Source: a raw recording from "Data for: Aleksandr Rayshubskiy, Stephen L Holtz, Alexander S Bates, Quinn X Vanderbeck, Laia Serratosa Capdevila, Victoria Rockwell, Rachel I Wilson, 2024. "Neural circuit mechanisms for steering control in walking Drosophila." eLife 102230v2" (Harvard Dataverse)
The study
The authors study neural circuits for steering in walking Drosophila. This archive part holds 177 two-photon trials of the central complex from four experimental and four control flies. Labels suggest that pump puffs (presumably ATP) were meant to activate P-EN1 neurons through the ATP-gated channel P2X2 while E-PG compass neurons were imaged.

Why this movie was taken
It is one control trial, inferred to carry P2X2 without a P-EN1 driver, in a living fly inferred to be tethered on a ball. Top: green, inferred GCaMP6f in E-PG neurons (60D05), brighter when calcium rises; magenta, red detector, source unknown. Bottom: green dF/F of the same field, black-red-yellow-white for 0 to 2.4, relative to each pixel's 20th percentile. 250 frames, 0.2421 s each, cover 0 to 60.5 s. Inferred puffs: 3.4, 12.9, 21.2, 30.5, 35.8, 46.0, 51.9 s; substance, dose and site unrecorded. Each frame averages 3 volumes of 16 planes (nominal step 4 µm), so depths overlap. Smoothed, no motion correction: brain movement can change dF/F. The neuropil is not named; scale and orientation are unknown. Walking is not shown.

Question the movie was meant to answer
How does the E-PG signal behave over time in a control fly, and does it change around the puffs?

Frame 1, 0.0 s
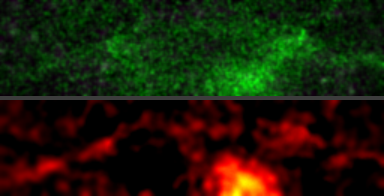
E-PG neurons are the fly's compass cells. In other work, each links one wedge of the ellipsoid body to a glomerulus of the protocerebral bridge, and recurrent excitation with broad inhibition confines their activity to a "bump" in the ellipsoid body, repeated in each half of the bridge. P-EN neurons receive E-PG input along with turning signals, and feed back to E-PGs with an offset, moving the bump as the fly turns. ATP puffs would depolarize P-EN1 cells that express P2X2. This fly presumably lacks the driver, so it tests whether puffing alone, leaky P2X2 or native purine receptors disturb the compass, against a bump that normally wanders with walking.

Before the first inferred puff, the E-PG population is already unevenly active: one compact group of neurites holds high calcium, its GCaMP6f signal well above its own low level, while the adjoining arm is bright in raw fluorescence but only modestly raised in dF/F, so much of that brightness is probably resting indicator or dense neurite. A weak, broken band on the opposite side could be a partner bump if this is the bridge, but noise is comparable. The active group meets the field edge, so its full extent is unseen, and one frame cannot separate a bump from brain displacement.

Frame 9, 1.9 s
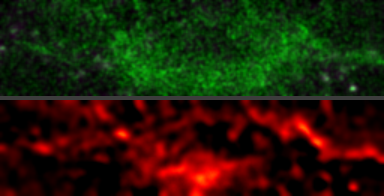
E-PG activity rises, then weakens and shifts along the arc, all before the first inferred puff, so puffing cannot explain it. Calcium in the active group climbs until about 0.7 s, stays high to about 1.2 s and drops sharply by 1.7 s. By 1.9 s a weaker, broader patch lies nearer the middle of the arc, and raw GCaMP6f has dimmed in the original group while rising in the opposite arm. This reciprocal change favours a bump moving between neighbouring E-PGs over uniform dimming. Probably P-EN input, driven by a turn, excites the next E-PGs while inhibition quiets the old ones; GCaMP6f's slow decay would blur the handover. Walking is not shown, so this is a guess.

The two arms now form a shallow U, compatible with part of an ellipsoid-body ring, though the bridge remains possible. The faint opposite band noted earlier vanished by 0.2 s, so it was not a dependable partner bump. The thin streak along the other arm's outer edge persists from 0.2 s and could be slight brain displacement.

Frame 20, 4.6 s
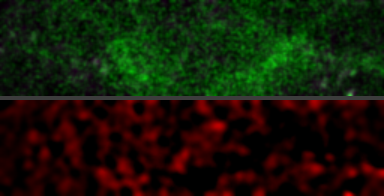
The E-PG activity keeps moving along the arc, away from the arm that carried the thin streak, and then dies out in the opposite arm. Calcium peaks near the middle at 1.9 s, lies nearer the opposite arm at 2.4 s and reaches that arm's base at 2.7 s, as strong there as it was near the middle, while raw GCaMP6f in that arm rises by about 30%. It falls to about half by 2.9 s, and from 3.6 s no coherent patch stands out from noise, leaving both arms visible mostly as probable resting GCaMP6f. The stepwise shift with preserved strength supports a travelling bump. Its loss could mean weaker E-PG drive, since in other work bump amplitude varies with turning speed (PMC5440168). But the heading signal persists in flies standing still (PMC9477501), so passage outside the imaged field, or a bump too weak to see, is as likely as a simple pause.

The decline precedes the 3.4 s inferred puff, and no E-PG rise follows within 1.2 s. This argues against strong, rapid off-target excitation, but not against inhibition hidden within the decline.

The streak nearly vanishes at 2.9 s, partly returns, then goes by 4.6 s, as nearby bright spots shift, strengthening the displacement reading. The bump makes its crossing while those spots hold one position, so displacement is unlikely to explain the movement.

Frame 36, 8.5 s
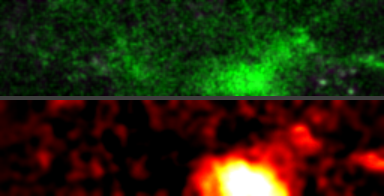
The E-PG bump re-forms and travels. Calcium stays at noise level until 5.8 s. A weak patch then appears at the base of one arm at 6.6 s, and activity lies faintly near the middle of the arc at 7.3 s. It strengthens sharply there by 7.8 s and reaches the base of the opposite arm by 8.5 s, where dF/F hits the display ceiling. The direction appears to be the reverse of the earlier drift, as if the fly turned the other way. Probably renewed walking raised E-PG gain while P-EN input moved the bump; neither is visible here.

As the new group rises, the arm left behind dims in raw GCaMP6f, as broad inhibition would predict, although a small depth shift could contribute. Bright spots still jitter, but far too little to produce this increase. Weaker signals at the active arm's tip and in a lateral process could be E-PG neurites or displacement.

Recovery starts about 3 s after the 3.4 s puff and stays local, so a direct puff effect is unlikely, though a delayed behavioural one remains possible.

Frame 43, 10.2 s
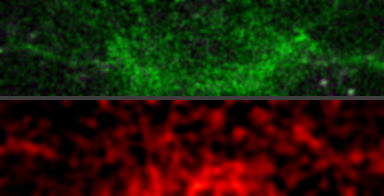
The E-PG bump holds its place, then weakens and slides back toward the middle of the arc, again without a puff nearby. Calcium stays near the display ceiling at the base of the arm until about 9.2 s, falls to about half by 9.7 s and is only weak and patchy by 10.2 s. As it falls, the middle of the arc becomes several times more active, peaking near 10.0 s, and by 10.2 s weak activity reaches the base of the opposite arm, where raw GCaMP6f rises above its earlier quiet level. GCaMP6f clearing at the old site cannot explain that gain, so neighbouring E-PGs were recruited while overall drive fell. Probably P-EN input from a turn pulled the weakening bump back, and inhibition on the other arm lifted; walking is not shown.

The arm's tip and the lateral process brighten until 9.0 to 9.2 s, while the base is already easing, then fade with it. Nearby bright spots move little, which favours calcium in E-PG neurites, possibly the branches that run toward the gall in other work. A faint process on the opposite side by 10.2 s could be its counterpart, or displacement.

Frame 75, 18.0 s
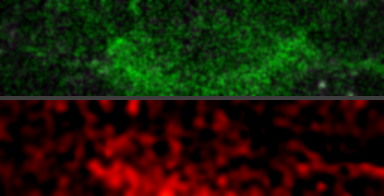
The E-PG population falls quiet, then re-forms a modest bump on the other side of the arc. The weak activity near the middle is gone by 11.4 s, leaving only a faint patch higher in the formerly active arm that could be displacement. Calcium is near noise at 12.6, 13.9 and 15.3 s. From about 16 s activity builds near the middle and spills toward the opposite arm; by 16.8 s a broad patch spans both, and by 18.0 s a weaker one sits at that arm's base, where raw GCaMP6f also brightens. The sequence suggests another bump moving opposite to the 7 to 8.5 s sweep. Probably renewed walking restored E-PG gain and a turn moved the bump.

The E-PGs were already quiet at the 12.9 s puff. A faint patch flickers at the base of that same arm at 13.4 to 13.6 s, just after a brief brain shift, and is gone by 13.9 s. It is no stronger than the weak patch at 6.6 s that no puff preceded closely, so it could be puff-evoked, spontaneous or partly displacement. Nothing here points to sustained off-target excitation, while inhibition would be hidden. Recovery again comes about 3 to 4 s after a puff, so a delayed behavioural effect remains possible, though two cases could be coincidence.

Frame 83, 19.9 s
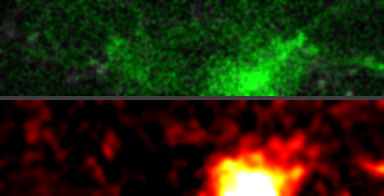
The E-PG bump reverses direction and intensifies, returning to the arm base it occupied at 8.5 to 9.2 s. Calcium at the other arm's base thins by 18.2 s, leaving weak activity spread through the middle. A compact patch forms on the far side of the middle by 18.7 s, strengthens through 19.2 s, then climbs steeply to the display ceiling by 19.7 s. By 19.9 s it is wider and slightly farther along the arm. The arm left behind dims in raw GCaMP6f, again matching broad inhibition. Probably a turn brought P-EN input to these E-PGs, and recurrent excitation amplified them as walking resumed.

The lateral process also brightens by 19.9 s, as it did alongside the earlier bump. A thin streak along the arm's outer edge at 19.0 s largely fades by 19.2 s, so it is probably displacement.

This surge starts almost 6 s after the 12.9 s puff and precedes the next at 21.2 s, so it looks spontaneous. If the bump persists, that puff could reveal inhibition hidden earlier.

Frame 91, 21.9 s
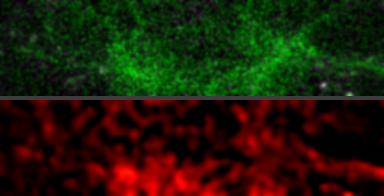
The E-PG bump fades at one arm base, and activity passes through the middle to the opposite base. Calcium peaks around 20.2 s, begins to fall from 20.7 s and is down to about 60% by 21.1 s, then keeps dropping at nearly the same rate to about a fifth by 21.6 s. A faint remnant spans the middle then, and by 21.9 s a modest patch centres on the other arm, where raw GCaMP6f rises above its quiet level. Probably network drive falls as a turn shifts the bump, with inhibition on that side lifting.

The 21.2 s puff arrives when the decline is well under way, and the rate hardly changes across it, so the puff neither started the fall nor clearly hastened it. The puff-free collapse at 9.2 to 10.2 s ran at a similar pace, and the new activity opposite argues against global inhibition.

The arm's tip is bright while nearby spots sit steady from 20.2 to 21.4 s and fades with the base, so much of it is probably E-PG calcium. The thin band along the lateral process at 21.9 s comes with a spot shift, so it is probably displacement rather than lasting activity.

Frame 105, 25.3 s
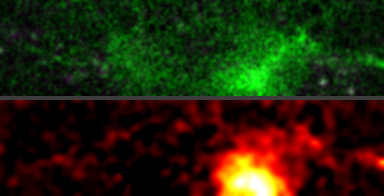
The E-PG network falls silent, then abruptly re-forms a strong bump beside the middle of the arc. The weak activity at the opposite arm base is lost by 22.4 s and calcium stays near noise through 24.1 s, apart from a faint patch low in that arm. By 24.8 s a compact group reaches the display ceiling, and by 25.3 s it is broader, slightly farther along its arm and extending up it, while raw GCaMP6f dims opposite. Probably recurrent excitation amplified these E-PGs as walking resumed, with inhibition suppressing their rivals. The bump first appears against the field edge, so it could also have moved in from outside. Bright reference spots fade at 24.8 s but return by 25.3 s while the bump persists, so displacement is not its main cause.

The opposite-side activity that I took as evidence against inhibition by the 21.2 s puff was brief, so transient suppression or a puff-induced pause remains possible. This is the third recovery about 3 to 4 s after a puff, though the 18.7 s surge shows bumps also strengthen without that timing.

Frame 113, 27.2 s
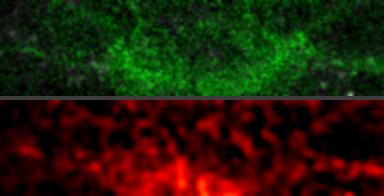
The E-PG bump holds its place beside the middle of the arc, then weakens as it moves across toward the opposite arm. Calcium stays at the display ceiling until about 26.0 s, then falls steadily, to little more than half by 26.5 s and a third by 27.0 s. Meanwhile the middle becomes active from 26.7 s and the opposite arm's base from 27.0 s, so by 27.2 s a broad, modest patch spans both, and raw GCaMP6f there exceeds its quiet level. The old site cannot supply that gain, so new E-PGs were recruited at lower drive, as at 10.0 s. Probably a turn carried the bump across while network drive fell and inhibition on the other arm lifted. The decline starts nearly 5 s after the 21.2 s puff and well before the next, adding another puff-free collapse.

The arm's tip and lateral process peak near 26.0 s and fade with the bump, mostly while reference spots hold still, which favours E-PG calcium; the spot shift at 27.0 s blurs what remains. A faint opposite process reappears, as at 10.2 s, perhaps its counterpart.

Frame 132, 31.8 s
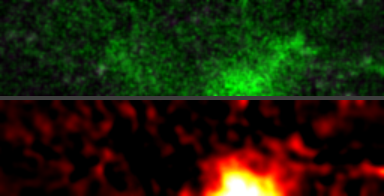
The E-PG network falls quiet as its last activity drifts into the arm opposite the recent bump, then ignites again at that bump's former arm base. Calcium leaves the middle by 27.9 s, lingers faintly low in the far arm at 28.7 s, and is near noise at 29.6 and 30.4 s. A weak, broad patch spans the middle by 31.1 s, and by 31.8 s a compact group exceeds the display ceiling while raw GCaMP6f dims in the other arm. Probably a turn set the position, and recurrent excitation with broad inhibition sharpened it.

The network was silent just before the 30.5 s puff and rose within about 0.6 s, so my 3 to 4 s delay pattern does not hold. Rapid excitation or a startle-driven walk is possible, but puff-free surges at 7.8 and 19.7 s looked similar, and a direct effect need not be so local.

Reference spots fade at 31.8 s, so displacement may add to the arm-tip signal, but hardly explains the whole bump.

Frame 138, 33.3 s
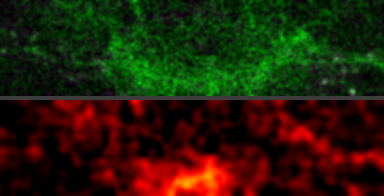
The E-PG bump holds its place at the arm base, then collapses and hands over toward the other arm. Calcium stays near or above the display ceiling from 31.8 to 32.8 s, falls steeply by 33.0 s to weak activity spanning the middle, then strengthens by 33.3 s near the middle, now nearer the opposite arm. Raw GCaMP6f in that opposite arm recovers as the old group dims. Because the new group rises after the old one falls, this looks more like bump movement than the fading remnant at 27.2 s. Probably a turn let P-EN input recruit neighbouring E-PGs while inhibition quieted the old ones.

Nearby reference spots stay visible through the drop, so displacement is unlikely to be its main cause. The arm's tip peaks at 32.8 s and then fades, which gives some support back to calcium there.

The plateau outlasts the 30.5 s puff by over 2 s, arguing against strong, sustained inhibition; rapid excitation remains unresolved.

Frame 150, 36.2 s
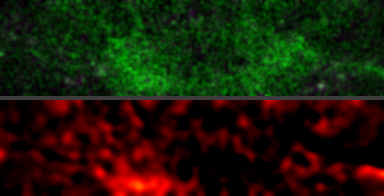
The E-PG bump completes its move into the opposite arm, then fades slowly there. Calcium shifts from beside the middle at 33.3 s to that arm's base by 33.8 to 34.3 s, keeping its strength, which supports the handover inferred earlier. It then declines in stages, still at about 60% of its peak at 35.0 to 35.5 s and weak by 35.7 s. Probably P-EN input from a turn carried the bump across before network drive fell. This fade over more than a second is gentler than the collapses at the other arm base. Reference spots shift at 34.7 s but are back by 35.2 s while the patch remains, so displacement explains neither the patch nor its loss.

The decline precedes the 35.8 s puff. At 36.2 s a modest patch strengthens again at the same arm base, about twice as strong as just before, and raw GCaMP6f brightens there. A rapid puff effect or spontaneous re-ignition is possible, but the spots shift again in that frame, so it needs to persist to count.

The lateral process beside the old arm brightens at 34.7 and 36.2 s only with these shifts, so displacement probably explains it there. Its opposite counterpart streaks at 33.8 to 34.3 s beside the active arm, leaving side-matched calcium possible.

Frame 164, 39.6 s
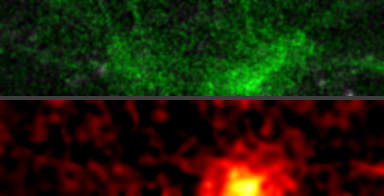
The E-PG network idles at a low level, then a weak bump crosses from one side of the arc to the other and ignites at the opposite arm base. The 36.2 s patch lasts one more frame and drops to weak, diffuse signal by 36.7 s, so it fails the persistence test and was probably a brief flicker. Faint activity lingers low in that arm and beside the middle, most visibly at 37.2 to 37.4 s, before dropping at 37.7 s. A faint patch gathers between the old arm base and the middle by 38.4 s, lies just past the middle by 39.1 s, and by 39.6 s is strong and compact at the far arm's base, while raw GCaMP6f dims in the arm left behind. Probably P-EN input from a turn moved the bump as recurrent excitation amplified it. Reference spots dim and shift at times, but cannot easily explain such an ordered, growing sequence.

No sustained E-PG rise follows the 35.8 s puff directly. Strong recovery at 3 to 4 s revives the delayed-behaviour possibility, although the 30.5 s puff remains an exception. The lateral process brightens at 38.4 s, before its arm activates, further weakening their link.

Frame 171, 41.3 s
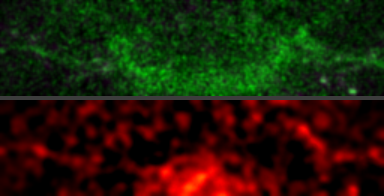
The E-PG bump peaks at the arm base, then collapses and moves back toward the middle of the arc, reversing its recent crossing. Calcium climbs past the display ceiling by 40.1 to 40.3 s, falls steeply by 40.8 s and by 41.1 to 41.3 s is a modest patch near the middle. That region was near noise at the peak, so the patch reflects newly recruited E-PGs, not just slow GCaMP6f decay at the old site. Probably a reversed turn redirected P-EN input as overall drive fell. Raw GCaMP6f in the opposite arm dims at the peak and recovers afterward, again fitting broad inhibition that lifts.

Reference spots remain visible at 40.8 s, so displacement is unlikely to explain the collapse. The arm's tip and lateral process brighten with the bump but outlast it, leaving calcium and displacement mixed there.

The collapse comes about 5 s after the 35.8 s puff and well before the next, so a direct puff effect is unlikely.

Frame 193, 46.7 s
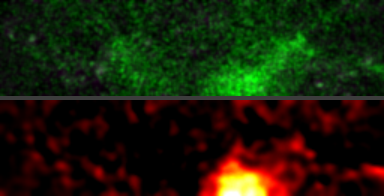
The E-PG bump fades, re-forms in the opposite arm, then crosses back and ignites at the arm base it held at about 40 s. The patch near the middle is weak by 42.3 s and near noise by 43.0 s. Activity gathers low in the other arm at 44.0 s, strengthens at its base by 44.9 s and has moved toward the middle by 45.7 s. A faint patch lies just past the middle at 45.9 to 46.2 s, then becomes more than four times stronger by 46.4 s, the steepest rise so far. By 46.7 s a compact group beyond the middle reaches the display ceiling, while raw GCaMP6f dims in the arm left behind. Probably P-EN input from a turn moved the bump, and recurrent excitation with broad inhibition sharpened it.

The shift begins before the 46.0 s puff, but the steep step comes within about half a second after it. Rapid excitation or startled walking is therefore a real possibility here, as after the 30.5 s puff. However, the faint patch was already in place, the bump rises where puff-free surges rise, and a direct effect need not be so local.

Reference spots shift at 44.9 and from 46.4 to 46.7 s, when the lateral process beside the newly active arm brightens, favouring displacement there; the shift hardly explains the ordered crossing.

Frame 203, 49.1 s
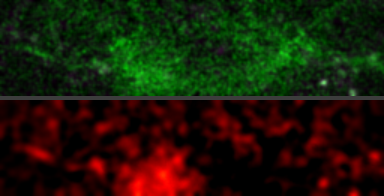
The E-PG bump peaks, then weakens and crosses back into the opposite arm. Calcium stays above the display ceiling at the arm base through 47.4 s, eases by 47.9 s and is weak across the middle by 48.6 s. By 49.1 s a modest patch sits at the other arm's base, where raw GCaMP6f is brighter, while the old site is near noise. Probably a turn redirected P-EN input as network drive fell, shifting inhibition to the old side.

The peak outlasts the 46.0 s puff by over 1 s, so strong, immediate inhibition is unlikely. The 30.5 s puff had a similar rise, peak and crossing, but the 35.8 s puff did not, so a consistent direct effect remains unsupported.

The arm's tip is bright at 47.4 s and near noise at 49.1 s, although reference spots lie in nearly the same places. The lateral process also weakens and its opposite counterpart brightens, shifting my view back toward side-matched E-PG calcium in these neurites, with displacement adding at times.

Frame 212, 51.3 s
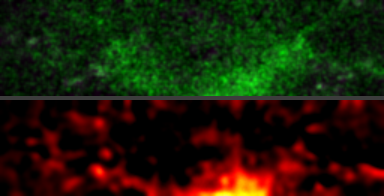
The E-PG network lets its bump die out in one arm, then ignites a strong one on the other side of the arc. Calcium at the old arm base stays modest to 49.8 s, halves by 50.1 s and is near noise by 50.5 s. A small patch appears just past the middle at 51.0 s and nears the display ceiling by 51.3 s, while raw GCaMP6f dims in the arm left behind. No patch visibly crosses the middle, so this could be fading and re-ignition, or passage beyond the field edge. Probably a turn set the new position, and recurrent excitation with broad inhibition sharpened it. Reference spots are steady from 50.5 to 51.0 s, so displacement does not explain the start, although they shift at 51.3 s.

The surge begins about 5 s after the 46.0 s puff and before the next at 51.9 s, showing again that such rapid rises need no puff.

The lateral process brightens at 49.8 s beside the inactive arm only as spots shift, so displacement explains it and it says little about side-matched calcium.

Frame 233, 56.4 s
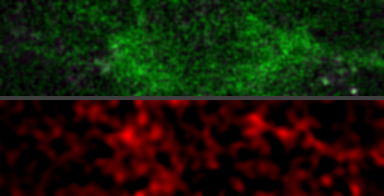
The E-PG bump peaks, collapses and hands over to the opposite arm, where it dies out. At 52.0 s calcium is high at the arm base, though below most earlier peaks; by 53.0 s weak activity spans the middle, and by 53.9 s it sits at the other arm's base, where raw GCaMP6f has recovered. It spreads up that arm by 54.7 s, remains as a weak patch until 55.4 s and dwindles toward noise by 56.4 s. Probably a turn redirected P-EN input while network drive fell. Reference spots barely move from 52.0 to 53.0 s, so displacement does not explain the collapse.

The drop falls within about 1 s of the 51.9 s puff, so inhibition could have hastened it. But the ordered handover resembles puff-free crossings, and the 30.5 and 46.0 s puffs left strong bumps standing for longer. With no strong recovery 4.5 s after this puff, the delayed 3 to 4 s effect also looks less consistent.

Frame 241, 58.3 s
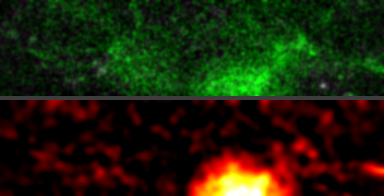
The E-PG network stays quiet for about another second, then re-ignites a strong bump just past the middle of the arc, on the side opposite the arm where activity last died out. Calcium is near noise from 56.6 to 57.6 s, with only faint flickers low in the old arm. By 58.1 s a compact group is already strong, and by 58.3 s it exceeds the display ceiling in nearly the same place, while raw GCaMP6f dims in the other arm. This looks more like local ignition than a crossing, although the bump meets the field edge and could have entered from outside. Probably recurrent excitation amplified these E-PGs as walking resumed, with broad inhibition suppressing the rest.

Reference spots hold steady through 58.1 s, so displacement does not explain the onset. One fades at 58.3 s as the lateral process brightens, leaving that signal ambiguous.

The rise comes about 6 s after the last inferred puff, further weakening the 3 to 4 s delay idea.

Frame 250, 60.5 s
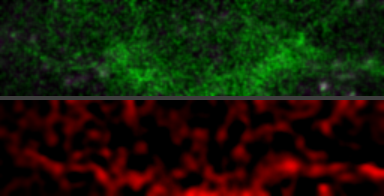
The E-PG bump holds, then fades without re-forming before the recording ends. Calcium stays near or above the display ceiling from 58.3 to 59.0 s, while activity also extends into the middle of the arc. It then declines steadily, to about a third by 60.0 s, is weak and spread across the middle at 60.3 s and is near noise by 60.5 s. Raw GCaMP6f recovers in the opposite arm, but no compact patch forms there, so this is loss of activity more than a handover. Probably network drive fell, lifting inhibition. A walking pause alone is a doubtful cause, because in other work the heading signal persists in flies standing still (PMC9477501); the bump may have become too weak to see or left the field. Reference spots are steady from 59.0 to 60.3 s, so displacement does not explain the fade. The arm's tip peaks around 59.0 to 59.3 s and fades too, favouring calcium there; thin bands at 60.5 s come with another spot shift.

This loss comes over 7 s after the last inferred puff. Across the trial, bumps form, travel and fade with or without nearby puffs, so no consistent puff effect emerges, though brief or walking-mediated effects cannot be excluded.

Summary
E-PG neurons represent heading as a local calcium bump. In other work, recurrent excitation and broad inhibition shape the bump, and P-EN input moves it as the fly turns. The arc here fits part of the ellipsoid body. The bridge, which carries two copies of the bump (PMC10881393), is less likely, because the two arms were active in alternation and no paired bump appeared.

The bump was active at one arm base at the start (0.0 s), crossed the middle to reach the opposite arm at 2.7 s and faded by 3.6 s. It then repeatedly rose at or near that starting arm base, around 8, 20, 25, 32, 40, 47, 51 and 58 s, on average about every 7 s. Each strong state lasted about 1.4 to 2.4 s. As it weakened, activity passed into the middle of the arc every time, and in all but the last case on toward the other arm, most clearly at 2.7, 27 to 27.5, 33 to 34, 48 to 49 and 53 to 54 s. Activity there was weaker, less than half the usual peak. Raw GCaMP6f often dimmed in one arm as the other peaked. Between episodes calcium neared noise, and the last bump was lost by 60.5 s. Probably the fly turned back and forth, or kept turning while part of the ring lay outside the field; walking was not shown. A pause alone is a doubtful cause of the silences, because the heading signal persists in standing flies (PMC9477501).

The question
The movie answers this partly. It clearly shows that the E-PG signal forms, moves and fades repeatedly, but it shows no consistent change around the inferred puffs: peak activity changed by -0.04 dF/F on average between the second before and the second after a puff, well within chance (standard deviation about 0.17). The steep rise at 46.4 s, the fastest of the trial, and the rise to 31.8 s followed puffs closely, whereas those at 19.7, 51.3 and 58.1 s did not. Brief flickers at 13.6 and 36.2 s also followed puffs but did not last. Calcium was already low or falling at 3.4 s, and the decline near 21.2 s did not change pace at the puff. The drop after 51.9 s resembled puff-free ones at 9.7, 27.0, 40.8 and 59.8 s. A 3 to 4 s delayed recovery did not recur consistently. Two other trials of this fly showed similar alternation and no clear average puff effect. Seven puffs of inferred timing, unknown walking and displacement leave small, brief or behavioural effects unresolved. The genotype is also inferred, and one fly cannot establish absence of effect.

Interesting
1. The strongest bumps favour one arm base (8.5, 19.9, 25.8 s), and they favour it in two other trials of this fly too. This could mean a preferred heading or stronger local excitation, or uneven labelling, depth or pixel baseline. The recurrence is clear but its cause is not. Image the whole structure while rotating a visual cue and recording heading.

2. As one arm peaks, the other dims in raw GCaMP6f, to about 18% below its quiet level, even in frames without a brain shift (compare 31.8 and 46.7 s with 60.5 s). The reverse effect is weaker. Broad inhibition may suppress tonic E-PG activity, though depth shifts could add. I am moderately confident. Test with motion-corrected volumes and a stable red reference, while silencing candidate inhibitory cells such as Delta7 or ring neurons.

3. The bump fades to near noise, then re-ignites within about half a second, sometimes without a visible crossing (51.0, 58.1 s). A brief brain shift came within about half a second of every strong onset, more often than chance, as if the fly began to move then. The network may switch between low and high gain with movement and retain a hidden heading estimate; passage beyond the field could look similar. The bursts survive correction for the shifts, but the memory is speculative. Record ball motion in darkness with full-field imaging, and compare position before and after each silence with integrated turning.

